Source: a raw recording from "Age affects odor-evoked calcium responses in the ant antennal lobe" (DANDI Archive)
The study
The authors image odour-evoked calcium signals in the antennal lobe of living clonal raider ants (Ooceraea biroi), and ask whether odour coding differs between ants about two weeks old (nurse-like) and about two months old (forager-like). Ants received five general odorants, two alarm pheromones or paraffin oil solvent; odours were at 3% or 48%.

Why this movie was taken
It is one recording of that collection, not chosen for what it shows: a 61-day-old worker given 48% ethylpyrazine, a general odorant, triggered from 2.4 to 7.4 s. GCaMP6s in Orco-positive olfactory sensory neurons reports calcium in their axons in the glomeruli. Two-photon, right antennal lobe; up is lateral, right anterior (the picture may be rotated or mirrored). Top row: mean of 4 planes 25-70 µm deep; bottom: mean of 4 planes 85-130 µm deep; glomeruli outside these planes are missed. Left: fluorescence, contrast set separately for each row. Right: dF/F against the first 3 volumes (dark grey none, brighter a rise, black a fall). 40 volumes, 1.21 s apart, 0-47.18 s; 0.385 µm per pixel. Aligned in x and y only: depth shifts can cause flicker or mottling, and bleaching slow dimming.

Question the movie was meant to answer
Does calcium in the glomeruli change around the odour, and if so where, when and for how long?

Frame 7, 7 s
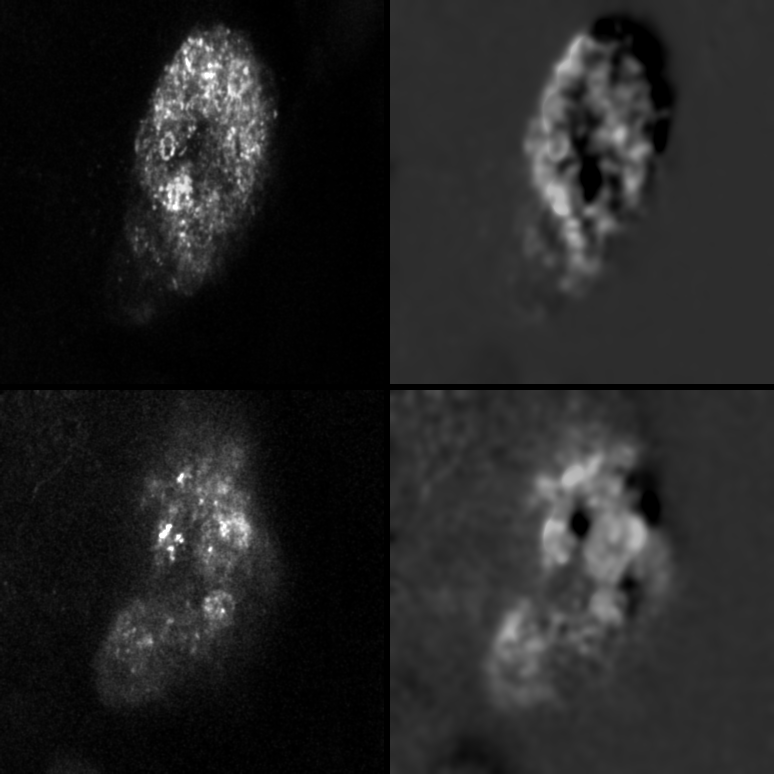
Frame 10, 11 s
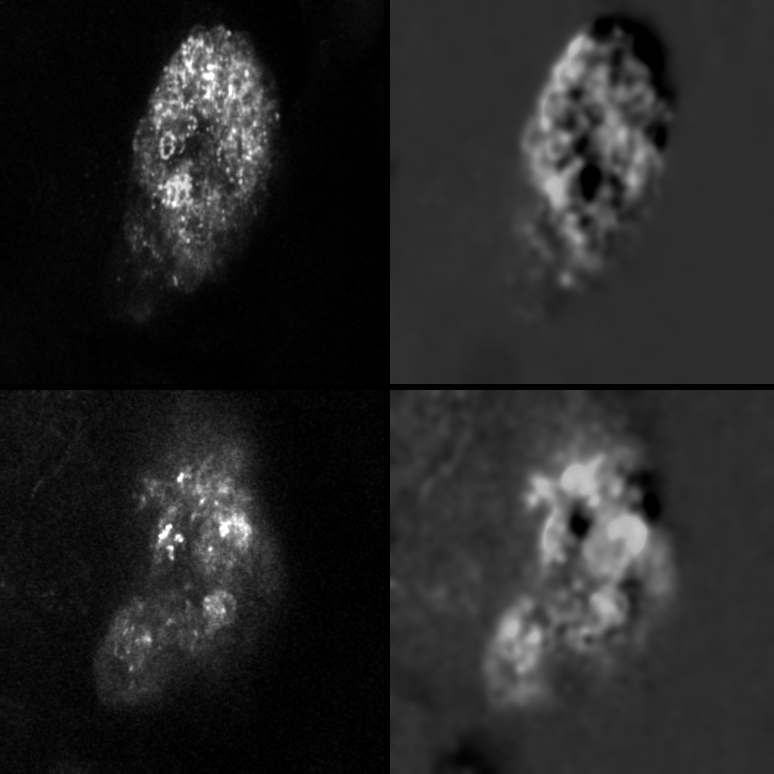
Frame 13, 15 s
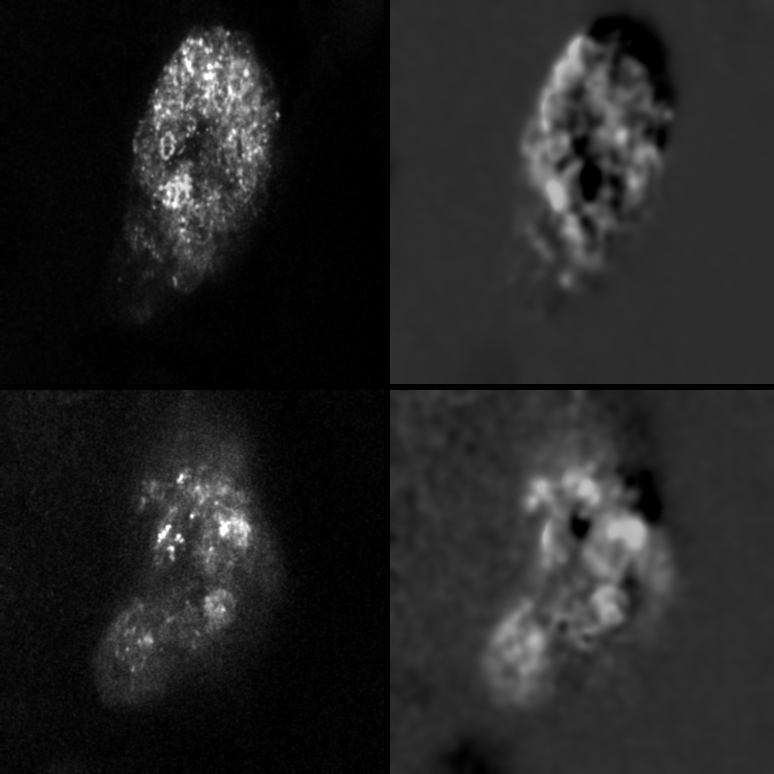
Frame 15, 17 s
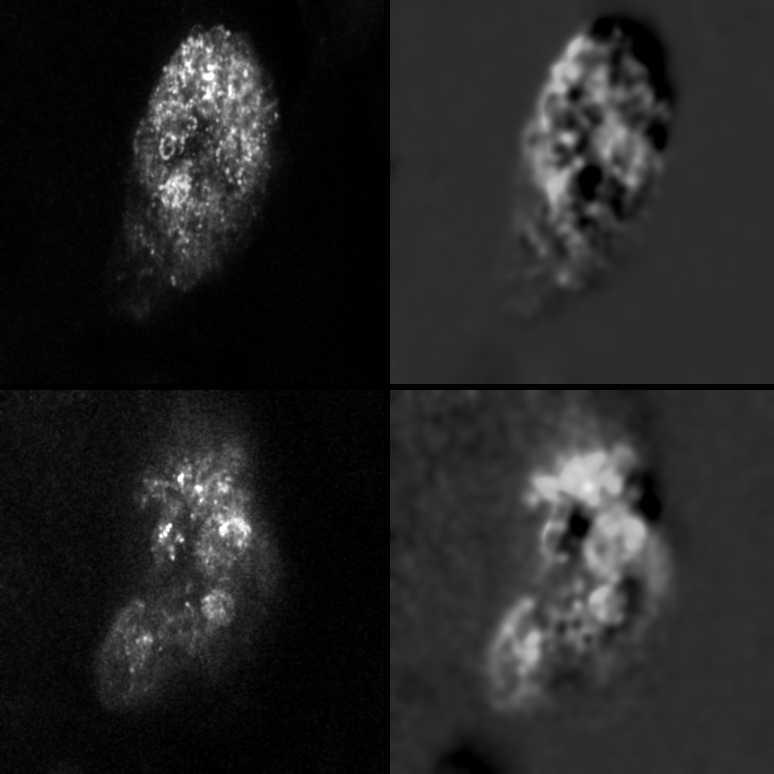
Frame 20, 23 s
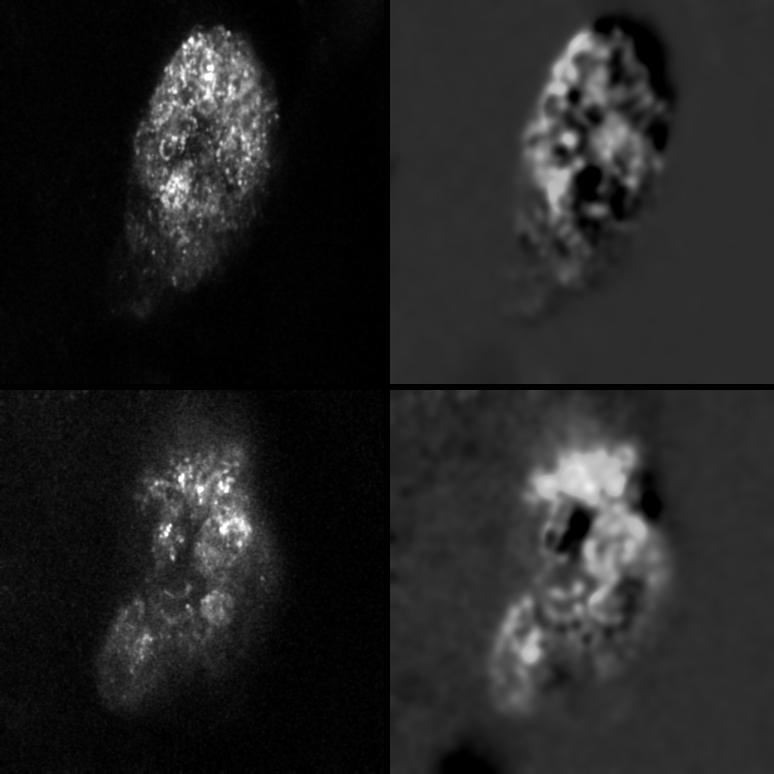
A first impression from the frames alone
One small glomerulus has a late, outlasting calcium rise that separates from tissue movement. Seen: this patch pulls ahead of the adjoining rounded glomerulus from about 7-8 s, becomes the strongest anterior signal at 10-11 s, holds to about 15 s and loses most of its lead by 21-23 s. At 4 s it had only risen in step with its neighbours. Established: Orco-positive axons of one receptor type converge on one glomerulus, and transduction normally begins in well under a second. Inference: the onset, about five seconds after the trigger and near the end of the pulse, suggests slow vapour arrival, weak receptor tuning, or firing that builds up or rebounds when odour is removed. The notes report the same patch rising slowly in a steadier repeat, while 3-hexanone acts faster in this ant, so a generally slow delivery line is less likely.

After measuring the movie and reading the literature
Small scent-map spot responds late to ethylpyrazine
In one older ant, a small spot in the brain's first smell centre brightened by about a quarter some six seconds after ethylpyrazine was triggered, in both of two trials, but two of three other ants also had late responses, so lateness does not single out this spot, and why it is late was not tested.

The antennal lobe is the ant's first smell centre. Axons carrying one receptor type gather in each glomerulus, so a brightening spot suggests one kind of sensory neuron is active. The first reader saw a small anterior spot rise late to ethylpyrazine and outlast the pulse.

What could not be tested comes first: no paraffin oil trial, vapour recording, varied pulse length or 3D stack was available. The cause of the delay is therefore untested.

The spot is seen in 2 of 2 ethylpyrazine trials of this ant. Raw brightness rises about 25% between 4-5 and 10 s, without saturation. With its location fixed from the other trial, the step is equalled by 0-1 of 212 other patches in the main movie and 0 of 212 in the repeat; letting each patch pick its best position gives 0-3 and 0. Evidence against is real: the largest rise in the main movie lies elsewhere, some early frames differ by 20% despite similar appearance, and between 10.9 and 15.7 s 3-18 patches exceed the spot. Averaging four planes while the brain moves in depth could have made part of it. The repeat makes motion an unlikely whole explanation.

The first clear frame is 8.5 s in both trials, with only marginal separation at 7.3 s. Because the nominal pulse ends at 7.4 s, a response to odour removal is not excluded. The reader's end point is not robust: relative to the rounded neighbour the lead persists past 28 s, relative to the ring it fades and rebounds, and the repeat keeps its lead.

Lateness does not single this spot out. Two of three other ants respond late. One, about ten times stronger, is clear from 6.0 s; a young ant is clear from 8.5 s; half-peak is 8.5-9.7 s in all four responding movies. The third ant shows none, although an added 20% rise would have stood out at 95% of positions. The authors' own windows take frames 1-5 as preceding typical responses and 9-14 as the peak. At this spot 3-hexanone is already above all 216 other patches at 3.6 s, in one trial of a stronger stimulus. My inference, about 60%, is that ethylpyrazine becomes effective late, by delivery or weak drive; these were not separated.

The source counts ethylpyrazine responders without discussing this timing in the text read. The nearest opened work, in another ant, already describes responses that peak after the odour or last for seconds, in projection neurons; fly receptor axons show prolonged and off responses. What remains new is one example, in one ant.

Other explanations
(a) Depth motion makes the signal: about 12%. For: 20% pre/early-frame differences at high NCC, larger rise elsewhere in the main movie. Against: same registered place in the steadier repeat, 0 of 212 patches as large. Motion need not be independent between trials of one ant.

(b) Receptor-specific slow build-up to ethylpyrazine: about 15%. For: faster to 3-hexanone at the same place (1 trial). Against: similar half-peak in 2 other ants. Not separable from weak drive here.

(c) OFF or rebound at odour removal: about 12%, raised from 5%. For: first clear frame is 8.5 s in both trials of this ant and in the young ant. Against: marginal separation at 7.3 s; rec_16046869 is clear at 6.0 s. Vapour offset at the antenna is unknown.

(d) Solvent, valve or mechanical response: about 5%. Untested here. Against: the paper reports that each ant had constant baseline to paraffin oil before the experiment; 3-hexanone has a different time course.

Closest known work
Nearest: PMC2841603 (opened). Ant Camponotus fellah: odour- and glomerulus-dependent calcium time courses, some peaking after stimulus end or staying up for seconds. Differs: projection neurons, responses within a second.

PMC5960692 (opened): Drosophila receptor axons show on, off and prolonged calcium responses, with pulses checked by photoionisation. Same compartment; different species and odours.

PMC11265976 (opened): source; counts ethylpyrazine responders, does not discuss their kinetics.

PMC3499765 (opened) and PMC11241008 (opened): latency and response speed differ between Drosophila receptor-neuron types; the latencies read in PMC3499765 are fractions of a second.

PMC6581506 (not opened; abstract): receptor-axon calcium is sustained in Drosophila.

PMC10334690: not in the open collection.

Left as new: only this one example, a late response to ethylpyrazine in one unidentified glomerulus of a clonal raider ant. No new mechanism is shown.

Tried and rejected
COULD PROCESSING HAVE MADE IT? Each row averages 4 planes 15 um apart, so overlapping glomeruli mix and depth shifts change brightness: this could produce part of the signal, and the unseen planes could hold larger responses. Rigid x-y alignment leaves depth motion. dF/F display is inflated by the displaced second volume; I used the fluorescence panel, converted with the stated contrast and gamma (approximate, clipped at the top). The 47 s clip is the whole recording, so no excerpting artefact, but 1.21 s sampling limits onset to about one frame. 

Withdrawn from my first version: that separation is 'already visible at 7.3 s' (marginal) and that other ants in general start before the pulse ends (clear in 1 of 2 responding ants). In the 3-hexanone movie the patch step is not exceptional because the response is broad: 6 of 216 patches exceed it, 12 of 216 selection-matched. Patch/second-glomerulus ratio was dropped for late times because that glomerulus fades; it rises to 1.8-2.0 after 20 s, opposite to the reader's loss of lead. Lobe-wide maximum in rec_16049113 (+0.27) lay at the panel edge. Glomeruli were not matched across ants. Delivery and volatility searches found no ethylpyrazine measurement. The 2026 ant spontaneous-activity preprint had no matching passage.

